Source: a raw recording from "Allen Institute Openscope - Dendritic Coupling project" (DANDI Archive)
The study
The project images apical dendrites and cell bodies of pyramidal neurons together in mouse visual cortex, to test whether their coupling depends on how well visual input matches predictions. Mice were habituated to Gabor-patch sequences and natural movies, whose patterns were violated in later sessions.

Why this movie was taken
It is an excerpt of one recording of many, not chosen for what it shows, and may be uneventful. Awake head-fixed male mouse 690226 (Cux2-CreERT2;Camk2a-tTA;Ai93, 169 days old), lateromedial visual area; wheel speed is 0 cm/s throughout. Layer 2/3 pyramidal neurons express GCaMP6f (brighter when calcium rises with activity). Two planes were recorded simultaneously by two-photon at 38.1 Hz: left, nominally 29 µm, aimed at apical dendrites (may include upper somata); right, nominally 164 µm, aimed at cell bodies. A bright cell can ghost at the same spot in the other panel. Gabor sequences run throughout (four 0.3 s images, then 0.3 s blank, every 1.5 s); surprise sequences from 7.9 to 12.1 s. 143 frames, 0 to 29.84 s, about 0.21 s each (8 raw frames averaged), so single images are barely resolved. Motion-corrected by the authors, lightly smoothed; contrast fixed but set separately per panel. Scale not recorded; the picture may be rotated or mirrored.

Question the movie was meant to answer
How does activity in each plane, and the relation between planes, vary over time during regular and pattern-violating sequences?

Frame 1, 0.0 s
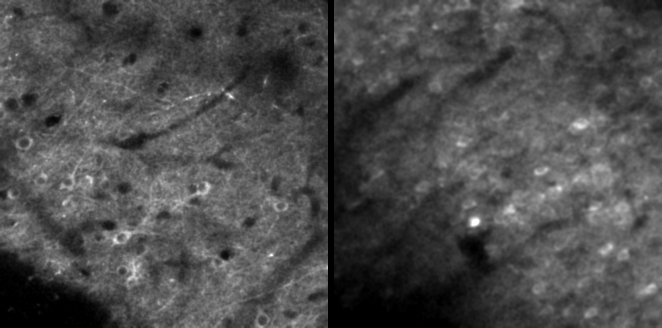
Layer 2/3 pyramidal neurons of the lateromedial visual area are imaged at two depths. Their somata and basal dendrites collect largely feedforward and local input, while their apical tufts near the pia receive much of the feedback thought to carry context or prediction. Spikes open voltage-gated calcium channels, and GCaMP6f reports the calcium rise; local dendritic events can do so too. The experiment asks whether tuft and soma activity stay coupled when a familiar Gabor sequence is violated, from 7.9 s.

The superficial plane holds a dense mesh of fine processes, with several bright dendritic segments beside a vessel. It also cuts through somata: GCaMP, largely excluded from nuclei, outlines cells as rings, some with dendrites radiating from them. This plane is therefore not purely dendritic, and its processes cannot be matched to particular deep cells by eye. Blood vessels make the dark tracks and spots, since plasma and red cells carry no indicator.

In the deep plane, scattered somata stand out from hazy neuropil. One compact, filled cell beside a dark gap is brightest; it may be firing, or have high resting calcium or indicator level. A single frame cannot separate these, so the network's state is only a baseline, with regular sequences running and the mouse stationary.

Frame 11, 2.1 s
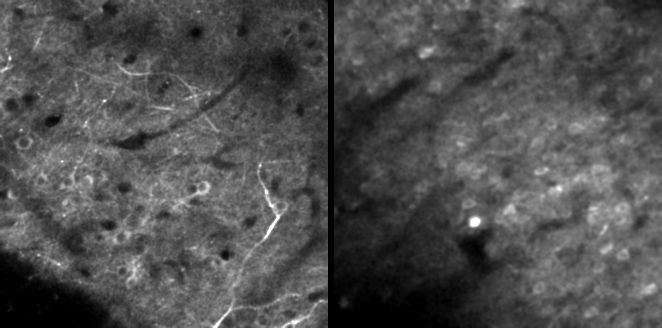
Individual pyramidal neurons fire brief, scattered bursts rather than activating together. In the deep plane, a ring-shaped soma beside a vessel, with faint dendrites, is bright by 0.4 s and nearly back to baseline by 1.5 s, when a second soma across the vessel flares and then fades. The filled cell by the dark gap also brightens around 1.5 s, so its signal is partly activity, not just high resting calcium or indicator. An upper-plane soma and its dendrites peak near 0.4 s and fade. A fan of three branches at the field edge then flashes at 0.6 to 0.8 s, with no soma in view to explain it.

By 2.1 s, a long branching dendrite in the superficial plane lights up along its length, as do finer branches near the vessel; neither was lit at 1.7 s. Calcium entry across so much of the arbor suggests backpropagating spikes or a dendritic spike. One deep soma brightens modestly from 1.9 s, but it lies well away from the dendrite and nothing links them; the dendrite also runs out of the field, so its own soma may lie elsewhere. A faint matching streak in the deep plane is probably its ghost.

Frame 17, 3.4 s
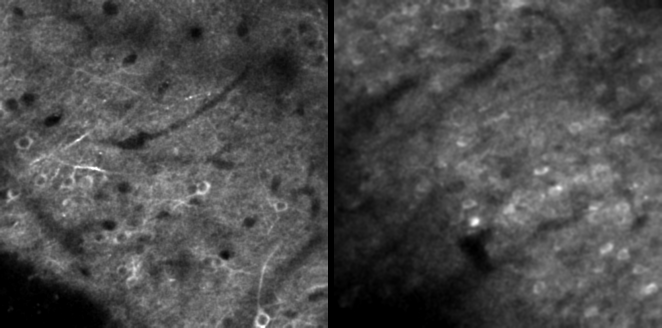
Activity passes from one small set of neurons to another, as expected of sparse layer 2/3 firing, with no event shared across the field. The long dendrite lit at 2.1 s loses most of its calcium signal by 2.5 s. Its thin stretches dim first and a thick segment glows longest, probably because thin processes, with more membrane per volume, clear calcium faster. The soma beside that segment never flares, so the dendrite may simply pass it.

An upper-plane soma and its attached process then brighten together, peaking at 2.5 to 2.7 s. At 3.4 s another soma, at the field edge, lights up with a long process leading to it. Such joint signals fit spikes invading the dendrite, though 0.2 s frames cannot show which came first. Separate dendritic segments also flash without an identifiable soma.

In the deep plane, the filled cell dims steadily but is still above its surroundings at 3.4 s, confirming that part of its brightness was activity. The soma that began to brighten with the long dendrite peaks at 2.3 s, when the dendrite is already fading, and is nearly dark by 2.7 s. It is distant from the dendrite, so this overlap may be chance, and the dendrites' parent cells may lie outside this plane.

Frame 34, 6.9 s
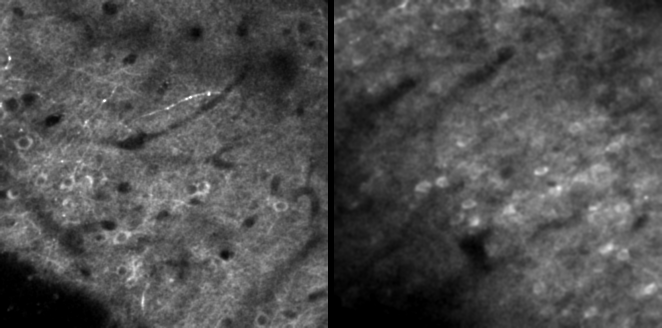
Still under regular sequences, the deep neurons take brief turns at firing, while one superficial process stays active for seconds. In the deep plane, a small cell between the filled one and the dark gap brightens from 3.6 s, peaks at 4.0 s and fades as the filled cell keeps dimming. A soma farther off flares at 5.0 s and is near baseline by 5.7 s, when two widely separated somata light up. One is dim again by 6.3 s; the other declines more slowly, probably after a longer burst, as its immediate neighbour brightens modestly.

Above, the edge soma with the long process stays bright past 3.4 s, brightens again at 4.2 s and falls dark by 4.6 s, so it probably fired a second burst. A beaded process along the vessel, faintly visible before, strengthens at 3.6 s, steps up again at 5.5 s and remains bright through 6.9 s. Repeated firing probably renews its calcium. It may be a thin dendrite or an axon, whose varicosities would explain the beads, so it is not necessarily a tuft signal.

The fan of edge branches that flashed at 0.6 to 0.8 s does so again at 6.3 s and mostly fades by 6.9 s, with no deep soma clearly sharing its timing. The recurring shape suggests one arbor.

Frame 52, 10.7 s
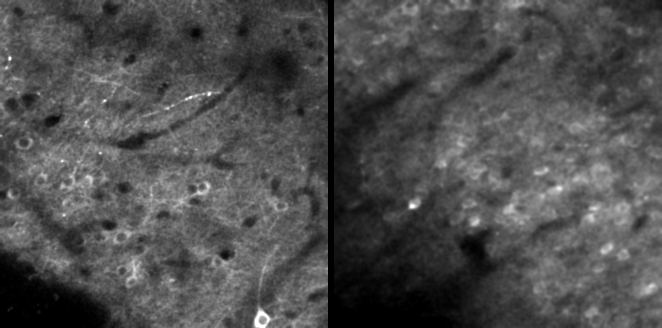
Strong bursts now follow one another in different neurons as the surprise sequences begin, but the network does not activate together. Beside the dark gap, another small deep cell, on a different side of the filled one from the cell active at 4.0 s, rises by 7.6 s, before the violation, peaks at 7.8 s and fades by 9.2 s. Another deep soma flares intensely at 8.0 to 8.2 s and is about half dimmed by 8.8 s, when a distant soma peaks. Others follow singly, one at 10.7 s. These brief, large transients probably reflect spike bursts; one excerpt cannot attribute them to surprise.

Above, dendritic segments among the somata light up at 8.6 to 8.8 s and fade by 9.5 s. The edge soma that fired at 3.4 s and its thick, tapering dendrite then brighten strongly together at 9.0 s, as backpropagating spikes would produce. By 9.7 s the dendrite has lost about half its signal while the soma is undiminished, and at 10.7 s the soma alone is still bright, consistent with faster clearance in thinner compartments. This is coupling within the upper plane; the faint matching deep signal is probably a ghost. A winding process near the dark margin flashes at 10.3 s. The beaded process stays active across surprise onset.

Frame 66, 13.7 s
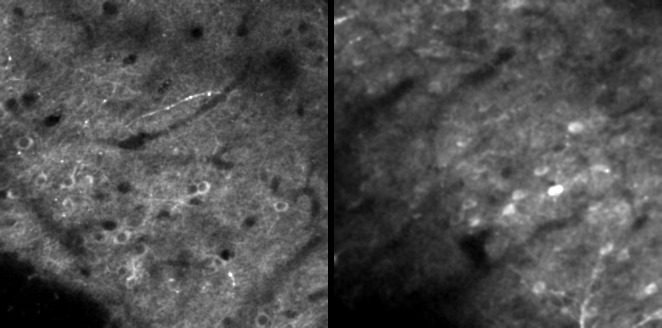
Deep pyramidal neurons fire a tight run of strong bursts around the return to regular sequences at 12.1 s. The soma lit at 10.7 s is nearly at baseline by 11.1 s, and another flares from 11.3 to 11.8 s. Two nearby somata are bright at 12.2 s and largely dim by 13.2 s. A third, already rising at 12.2 s, flares with a short proximal dendrite at 12.6 s and outlasts them. By 13.7 s another fires intensely as two neighbours brighten modestly. Shared input could cluster these bursts, but one transition cannot show that the sequence change caused them.

Above, the edge soma returns to near baseline by 12.2 s. A ring-shaped soma near the dark margin lights up alone at 11.3 s and holds its signal to 12.0 s. The winding process that passes close to it flashes at 11.8 s, in the same shape as at 10.3 s when this soma was silent, and mostly fades within 0.4 s. Soma and process therefore probably belong to different cells despite their overlap. At 13.7 s a long dendrite lights up in the deep plane with no superficial match, so it is probably real, its parent cell perhaps outside the field. The beaded process remains active.

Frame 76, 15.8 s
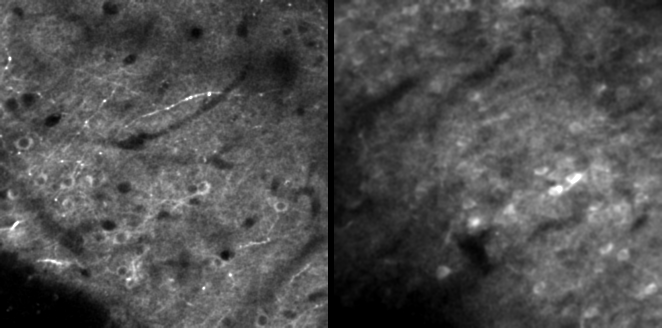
Activity keeps moving among small groups of deep neurons, then several superficial processes light up within two images. The strong deep burst persists through 14.3 s. That soma then loses its signal and is near baseline by 15.1 s, so its firing probably stopped or slowed. By 15.6 to 15.8 s it brightens again as an adjacent cell flares, perhaps because they share input, though light from the neighbour may contribute. A soma near the dark margin appears at 14.3 s, has lost most of its signal by 14.7 s and returns at 15.6 s, suggesting two brief bursts.

The long deep dendrite fades by 14.7 s. A branched process beside the dark gap lights at 15.1 s, then another dendrite at the field edge at 15.3 s; neither has a superficial match.

Above, edge dendrites flash at 14.3 s and mostly fade within 0.4 s. At 15.8 s a blurred soma at the field edge, just out of focus, lights up with a thick dendrite, and separate segments flash elsewhere while the beaded process brightens and extends across the vessel. They may belong to several neurons or axons; their timing alongside the deep flare does not establish coupling.

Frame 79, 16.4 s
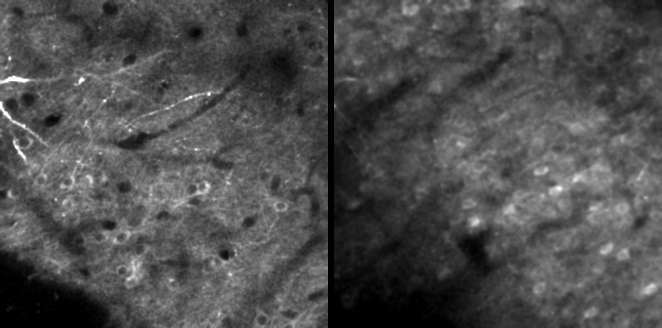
A large dendritic event now spreads through superficial branches at the field edge. Three thick branches are dark at 16.0 s, lit at 16.2 s and brighter at 16.4 s, when a faint thinner process continues from the upper one and a short isolated segment nearby is also bright. They are the fan that flashed more weakly at 0.6 to 0.8 and 6.3 s. Their repeated shared timing and fan-like arrangement suggest one neuron whose trunk lies outside the field, though several co-active cells remain possible. The growing signal probably reflects a spike burst invading the arbor, or a dendritic calcium spike, plus the indicator's rise time. The ring-shaped soma touching the lowest branch does not flare, so that branch probably just passes it. The faint deep streak at the same place is probably a ghost.

No deep soma clearly flares with this event. The adjacent deep pair is already dimming by 16.0 s, and the soma near the dark margin has fallen below half its peak by 16.4 s. The earlier superficial segments also fade, while the beaded process stays active but dimmer.

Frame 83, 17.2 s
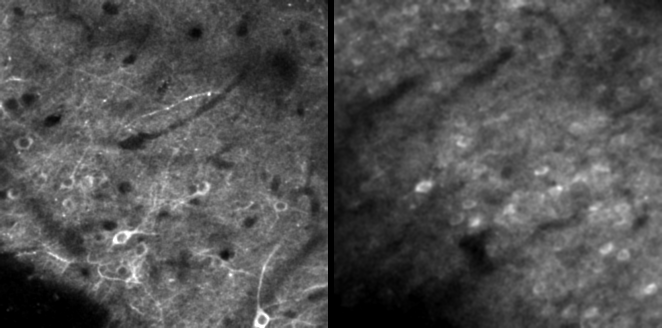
Several upper-plane neurons now fire almost together, the most synchronous activity so far, although most somata stay quiet. At 17.2 s two well-separated somata flare with their dendrites: the one that fired at 0.4 s, and the edge soma of 3.4 and 9.0 s with its long process. The winding process near the dark margin, a dendrite along that margin and other fine branches light up in the same image. Nearly all were dim at 17.0 s, so calcium rose within about 0.2 s. Spike bursts invading the dendrites are the likely cause; shared synaptic drive could align them, but these cells have each fired separately before, so chance overlap remains possible. The winding process also lit at 10.3 and 11.8 s without the nearer soma, so it probably belongs to another cell.

The earlier fan of branches holds at 16.6 s, then drops sharply by 16.8 s and is nearly gone by 17.0 s, its thick upper branch lasting longest. That fits one brief event followed by calcium clearance.

Deep somata follow different timing: one brightens at 16.6 s, another at 16.8 s, and a third flares at 17.0 s, just before the superficial group. They show no matching synchrony, so this burst is largely confined to the upper plane.

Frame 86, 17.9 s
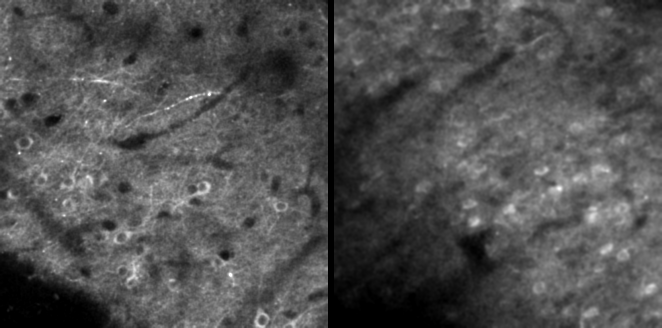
The synchronous upper-plane burst ends soon after it began, and activity passes to other processes. The two flaring somata and the winding process hold through 17.4 s, while the edge soma and the dendrite along the dark margin brighten further. The middle soma's fine side dendrite is already dimming at 17.4 s, before its cell body. By 17.7 s the winding and marginal processes have largely faded and both somata have dropped sharply. At 17.9 s the middle soma is near baseline, but the edge soma keeps about a third of its signal, although its long dendrite is almost dark. This fits one short spike burst per cell, followed by calcium clearance that is faster in thin branches; the unequal decay suggests that the edge soma fired longer or clears calcium more slowly.

A thin process far from these cells lights in part at 17.7 s and along a longer stretch by 17.9 s, its parent cell not visible. The beaded process persists.

In the deep plane, one soma fades from 17.2 s, another flares at 17.7 s and weakens by 17.9 s, and a dendrite beyond a vessel's end brightens without a superficial match. The planes still show no clear common timing.

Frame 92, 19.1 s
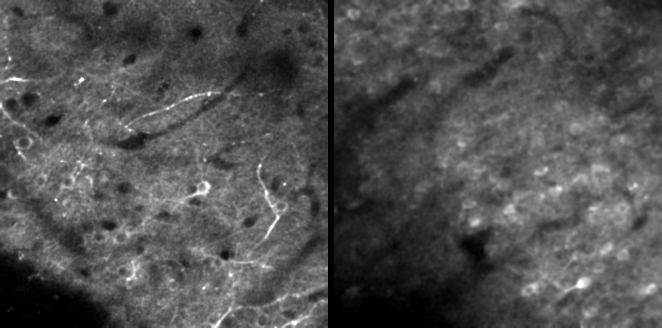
Activity builds through scattered fine processes, then surges in both planes at once, the clearest shared timing so far. In the upper plane, beaded segments among the somata light from 18.5 s, and the persistent process beside the vessel strengthens and extends across it by 18.7 s, suggesting renewed firing. The long dendrite of 2.1 s, passing a ring-shaped soma that again stays quiet, is faint at 18.9 s and intense at 19.1 s, together with the thick edge branches that lit with it then. The soma with the attached process that fired at 2.5 s, not one of those in the 17.2 s burst, also fires again, and the edge fan starts to rise. Groups of processes thus recur together, as cells with shared input, or parts of one arbor, would.

In the deep plane, a short dendrite-like segment lights at 18.5 to 18.7 s and fades. At 19.1 s a soma that was barely visible flares with branching dendrites, as a strong spike burst would produce, and a neighbouring soma brightens. The superficial plane has no matching soma there, so this is not a ghost. Common input could recruit these cells together, but one coincidence could be chance, and no superficial dendrite can be traced to the deep soma.

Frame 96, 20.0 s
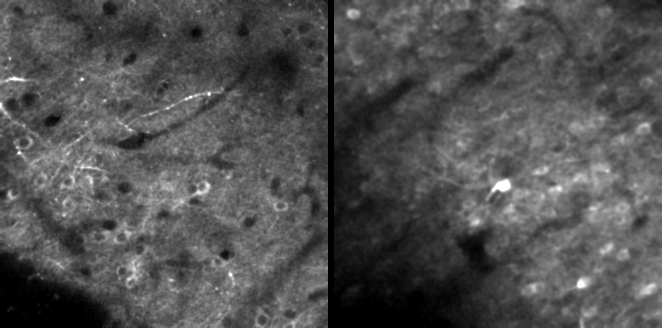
The joint surge breaks up within about a second, and activity passes to new neurons on different schedules. In the deep plane, the soma that flared at 19.1 s peaks with its dendrite at 19.3 s, then declines slowly. Its neighbour peaks about 0.2 s later and keeps about half its signal at 20.0 s, and a distant corner soma flares at 19.8 s. At 20.0 s another soma, inconspicuous at 19.8 s, becomes the brightest cell, with proximal dendrites and faint long processes lit, as an intense spike burst invading the arbor would produce.

Above, the dendrite passing the quiet ring-shaped soma loses more than half its signal by 19.3 s, when the soma with the attached process peaks before fading. The edge fan, the same branches as at 16.4 s, strengthens until 19.5 s and then declines, again without its neighbouring ring-shaped soma. It peaks later than the other dendrites, so the surge was not one synchronous event. Fine processes among somata light at 20.0 s alongside the new deep burst, but their paths do not visibly match its processes, so common drive or chance remains possible. The beaded process persists. The earlier shared timing therefore looks transient rather than sustained coupling.

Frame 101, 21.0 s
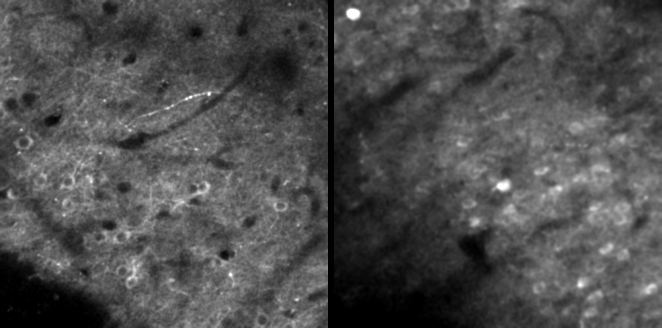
The strong deep burst winds down while a second deep neuron takes over, again without a shared event across planes. The soma that dominated at 20.0 s stays bright through 20.4 s, but its proximal dendrites are already weaker and nearly gone by 20.8 s, before the shrinking somatic signal. This again fits faster calcium clearance in thin branches once firing slows. The far-corner soma jumps to intense brightness at 20.4 s, when a faint process nearby also appears, and stays bright through 21.0 s, longer than most bursts here, probably because it keeps firing. Two cells in the same deep cluster flare one after the other, at 20.2 and 20.4 s, and quickly fade.

Above, the edge dendrites and fine processes among the somata drop sharply by 20.2 s. A thin process beside a vessel then lights from 20.4 s, peaks at 20.6 s and is gone by 21.0 s. It rises as the corner neuron does, but the two lie far apart with no visible link. The beaded process persists, suggesting continuing independent drive.

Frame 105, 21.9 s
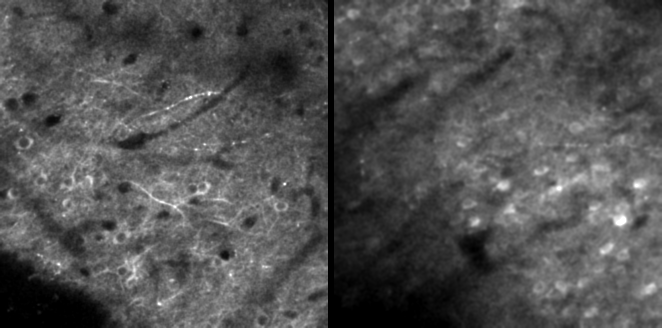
Activity changes hands again in both planes, with the cells rising at staggered times. In the deep plane, the far-corner soma loses its signal steadily from 21.2 s and is near baseline by 21.9 s, so its long burst has probably ended. One member of a touching pair of somata beside a vessel starts to rise at 21.4 s, peaks at 21.6 s and is only slightly dimmer at 21.9 s, when a second soma nearby brightens.

A beaded process in the deep plane, faint at 21.0 s, lights along a long stretch at 21.2 s and weakens by 21.9 s. No superficial process shares its path and timing, so it is probably a real axon or thin dendrite.

Above, processes at the field edge flash at 21.2 s and are mostly dark by 21.4 s. A branching dendrite among quiet somata is faint at 21.6 s and bright at 21.9 s, suggesting spikes or a dendritic event whose parent soma is not identifiable. It follows the deep flare by about one image, but no visible path links them. The persistent beaded process stays active.

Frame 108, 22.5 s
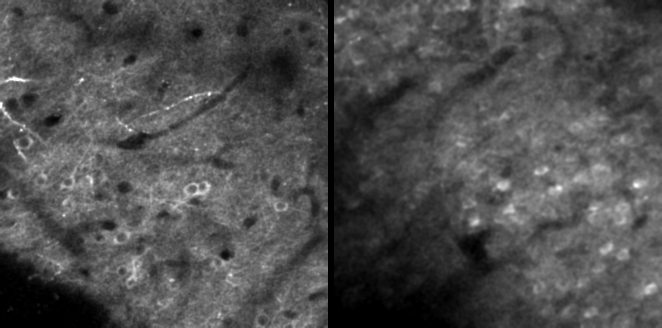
One superficial dendritic event ends as another begins at the field edge. The branching dendrite among the somata peaks at 22.1 s, when thin branches around a nearby vessel and separate processes farther away are also brighter. Most of these weaken sharply by 22.3 s, and the main dendrite is nearly dark by 22.5 s, consistent with brief calcium entry followed by clearance. One of two touching ring-shaped somata brightens modestly through 22.5 s, with a fine process leading toward the fading dendrite. That path could link them, but it may only be a crossing.

At 22.5 s, thick edge branches, dark at 22.3 s, light intensely beside a quiet ring-shaped soma. They are the fan of 16.4 and 19.5 s in nearly the same shape, so the same arbor has probably been recruited again, about three seconds after its last event. The persistent beaded process also extends toward the vessel.

In the deep plane, the soma that peaked at 21.6 s is near baseline by 22.3 s, when a neighbour peaks before dimming. No deep soma newly flares with the edge branches, so this event shows no visible coupling across planes.

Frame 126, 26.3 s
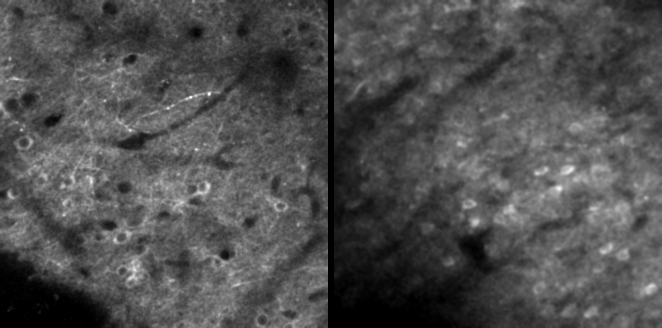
The same superficial arbor fires twice more while other groups in both planes surge and subside. At 23.1 s the edge fan is fading, joined by segments among the somata, a faint repeat of the long dendrite of 2.1 and 19.1 s, and its companion thick branches at another edge. In the deep plane, an edge soma and the cell that dominated at 20.0 s, brightening again since 22.7 s, are lit in the same image. This resembles the 19.1 s surge, and shared drive is again possible, but no process links the planes. Most of these dendrites are dark by 23.7 s, while the deep cell still holds about half its signal at 24.4 s.

Two upper-plane somata far apart then fire together at 24.2 s: the blurred edge soma of 15.8 s with its thick dendrite, and one at the opposite side. The fan is dark at 25.0 s, starts to light at 25.2 s, peaks at 25.4 s in nearly the same shape and is almost gone by 26.3 s. This strongly supports one recurrently active neuron, or cells that consistently fire together; its neighbouring ring-shaped soma again stays quiet. A deep soma flares at 25.2 s too, but flares again at 25.8 s as the fan fades, so their timing separates. The beaded process persists.

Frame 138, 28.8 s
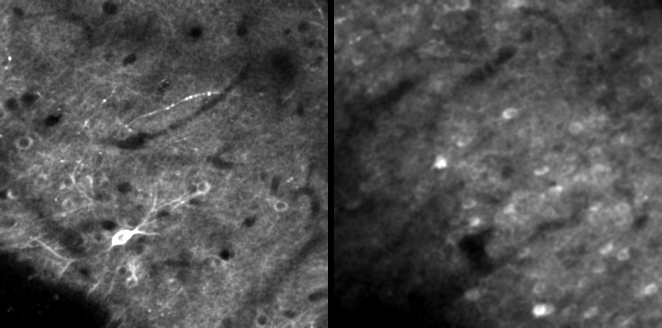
One upper-plane pyramidal neuron enters an intense burst that lights much of its visible arbor, the clearest soma-and-dendrite activation here. It is the neuron that fired at 0.4 and 17.2 s. Near baseline at 27.9 s, it is bright with proximal dendrites at 28.4 s and far brighter at 28.8 s, so firing probably continued across these images, with backpropagating spikes driving dendritic calcium entry. One dendrite runs toward a ring-shaped soma that does not flare; that soma's own process, seen at 2.5 and 19.1 s, takes the same course, so the two arbors probably overlap. Branches near the dark margin also brighten by 28.8 s; some may be its basal dendrites, but the connections are unclear.

Before this, two other upper somata fire briefly in turn, around 27.1 and 27.5 s. The edge fan flashes weakly at 27.7 s, and thick corner dendrites, also active at 14.3 s, flash at 28.4 s and fade.

In the deep plane, an edge dendrite is lit from 27.5 to 28.2 s. One soma flares at 27.9 s, dips, then recovers at 28.8 s; another, elsewhere, fires repeatedly from 27.9 s and peaks at 28.6 s. They overlap the upper burst, but have no upper-plane counterparts and no visible link to it, so shared drive remains a guess. The beaded process persists.

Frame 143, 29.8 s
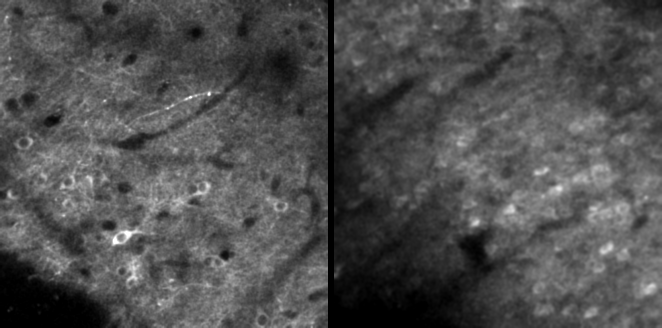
The upper-plane pyramidal neuron ends its burst and then fires again, this time with no deep partner. Its dendrites lose more than half their signal by 29.0 s and nearly all by 29.2 s, while the soma fades until about 29.6 s, again consistent with faster calcium clearance in thin branches. At 29.8 s the soma and a short proximal dendrite brighten sharply, probably a second, smaller or just-starting burst. The branches near the dark margin vanish with the first burst and faintly return with the second. That shared timing makes it likelier that they are this cell's own basal dendrites, though a co-active neighbour remains possible.

The ring-shaped soma at the end of the overlapping dendrite brightens modestly with its own process in the single image at 29.0 s, as this dendrite dims, so its brief firing is separate.

In the deep plane, the somata that were bright at 28.8 s decline over about a second, one still holding a third of its peak at 29.4 s, while another soma brightens modestly around 29.2 s. No deep soma clearly flares with the new upper burst, so their earlier overlap was not repeated. The beaded process remains active to the end.

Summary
Layer 2/3 pyramidal neurons spike in brief bursts, and GCaMP6f reports the calcium that enters their somata and dendrites. Through the movie, activity passed among small, changing groups of neurons while the mouse stayed stationary. Deep somata usually flared and faded within about 0.5 to 1.5 s, with stronger or longer bursts at 8.0 to 8.2, 13.4 to 14.3, 19.1 to 19.8 and 20.0 to 21.2 s. Superficially, a soma and its dendrites often lit together (9.0, 17.2 and 28.4 to 28.8 s), as backpropagating spikes would produce. Thin branches usually dimmed before somata, probably because their higher surface-to-volume ratio speeds calcium clearance; thinner dendrites often show faster calcium kinetics in other work (PMC12929537).

The same neurons and processes came back repeatedly. An edge soma fired at 3.4, 9.0 and 17.2 s, another upper soma at 0.4, 17.2, 28.4 and 29.8 s, and a long dendrite at 2.1 and 19.1 s, weakly at 23.1 s. A fan of branches at the field edge lit seven times. Several superficial cells fired nearly together at 17.2 s, and activity rose in both planes at 19.1 and 23.1 s, but each surge soon broke up.

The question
Partly answered. Activity over time is clear: it is sparse and mostly asynchronous in both planes, before, during and after the surprise sequences (7.9 to 12.1 s). Strong transients occurred then (8.2, 9.0 and 10.7 s), but comparable or larger ones came under regular sequences (17.2, 20.0 and 28.8 s). The superficial plane was somewhat more active during the surprise block than on average, but about one in eight other windows of that length matched it, and the deep plane was no more active, so no surprise effect is evident. The planes shared timing briefly at 19.1 and 23.1 s, but not at 17.2 or 29.8 s; over the clip, the amount of active tissue in the two planes did not covary (correlation 0.03, no better than after shifting one in time), though 30 s gives little power. Coupling between a dendrite and its own deep soma is not answered: no superficial process could be traced to a deep cell, and the superficial plane contains somata. One surprise block is too few, and 0.2 s images cannot order events.

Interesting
First, the beaded process beside the vessel was faintly visible from the start and stayed brighter from 3.6 s, while most neurons fired briefly. Its signal stepped up again near 5.5, 9.0, 13.0, 15.3, 18.5, 24.6 and 27.3 s, which favours repeated firing over high indicator alone. It could be an axon or a thin dendrite. Persistence is certain; identity is not. A z-stack or reconstruction, and raw-rate traces during blank screens, would help.

Second, the edge fan lit in nearly the same shape at 0.6, 6.3, 16.2, 19.1, 22.5, 25.2 and 27.7 s, so it is probably one arbor. The events came every 2.5 to 3.6 s late in the clip, but their onsets fell at scattered points of the 1.5 s sequence, so tight locking to one image is not supported. A slow change in excitability or input is possible. Aligning the whole recording to image onsets, against shuffled times, would test weaker tuning.

Third, overlap can mislead about which soma owns a dendrite. A winding process lit at 10.3, 11.8 and 17.2 s independently of a ring-shaped soma close beside it, whereas the branches near the dark margin followed one bursting neuron at both 28.8 and 29.8 s. Repeated co-activation, after removing cross-plane ghosts, would be a better test of parentage than one shared flash.

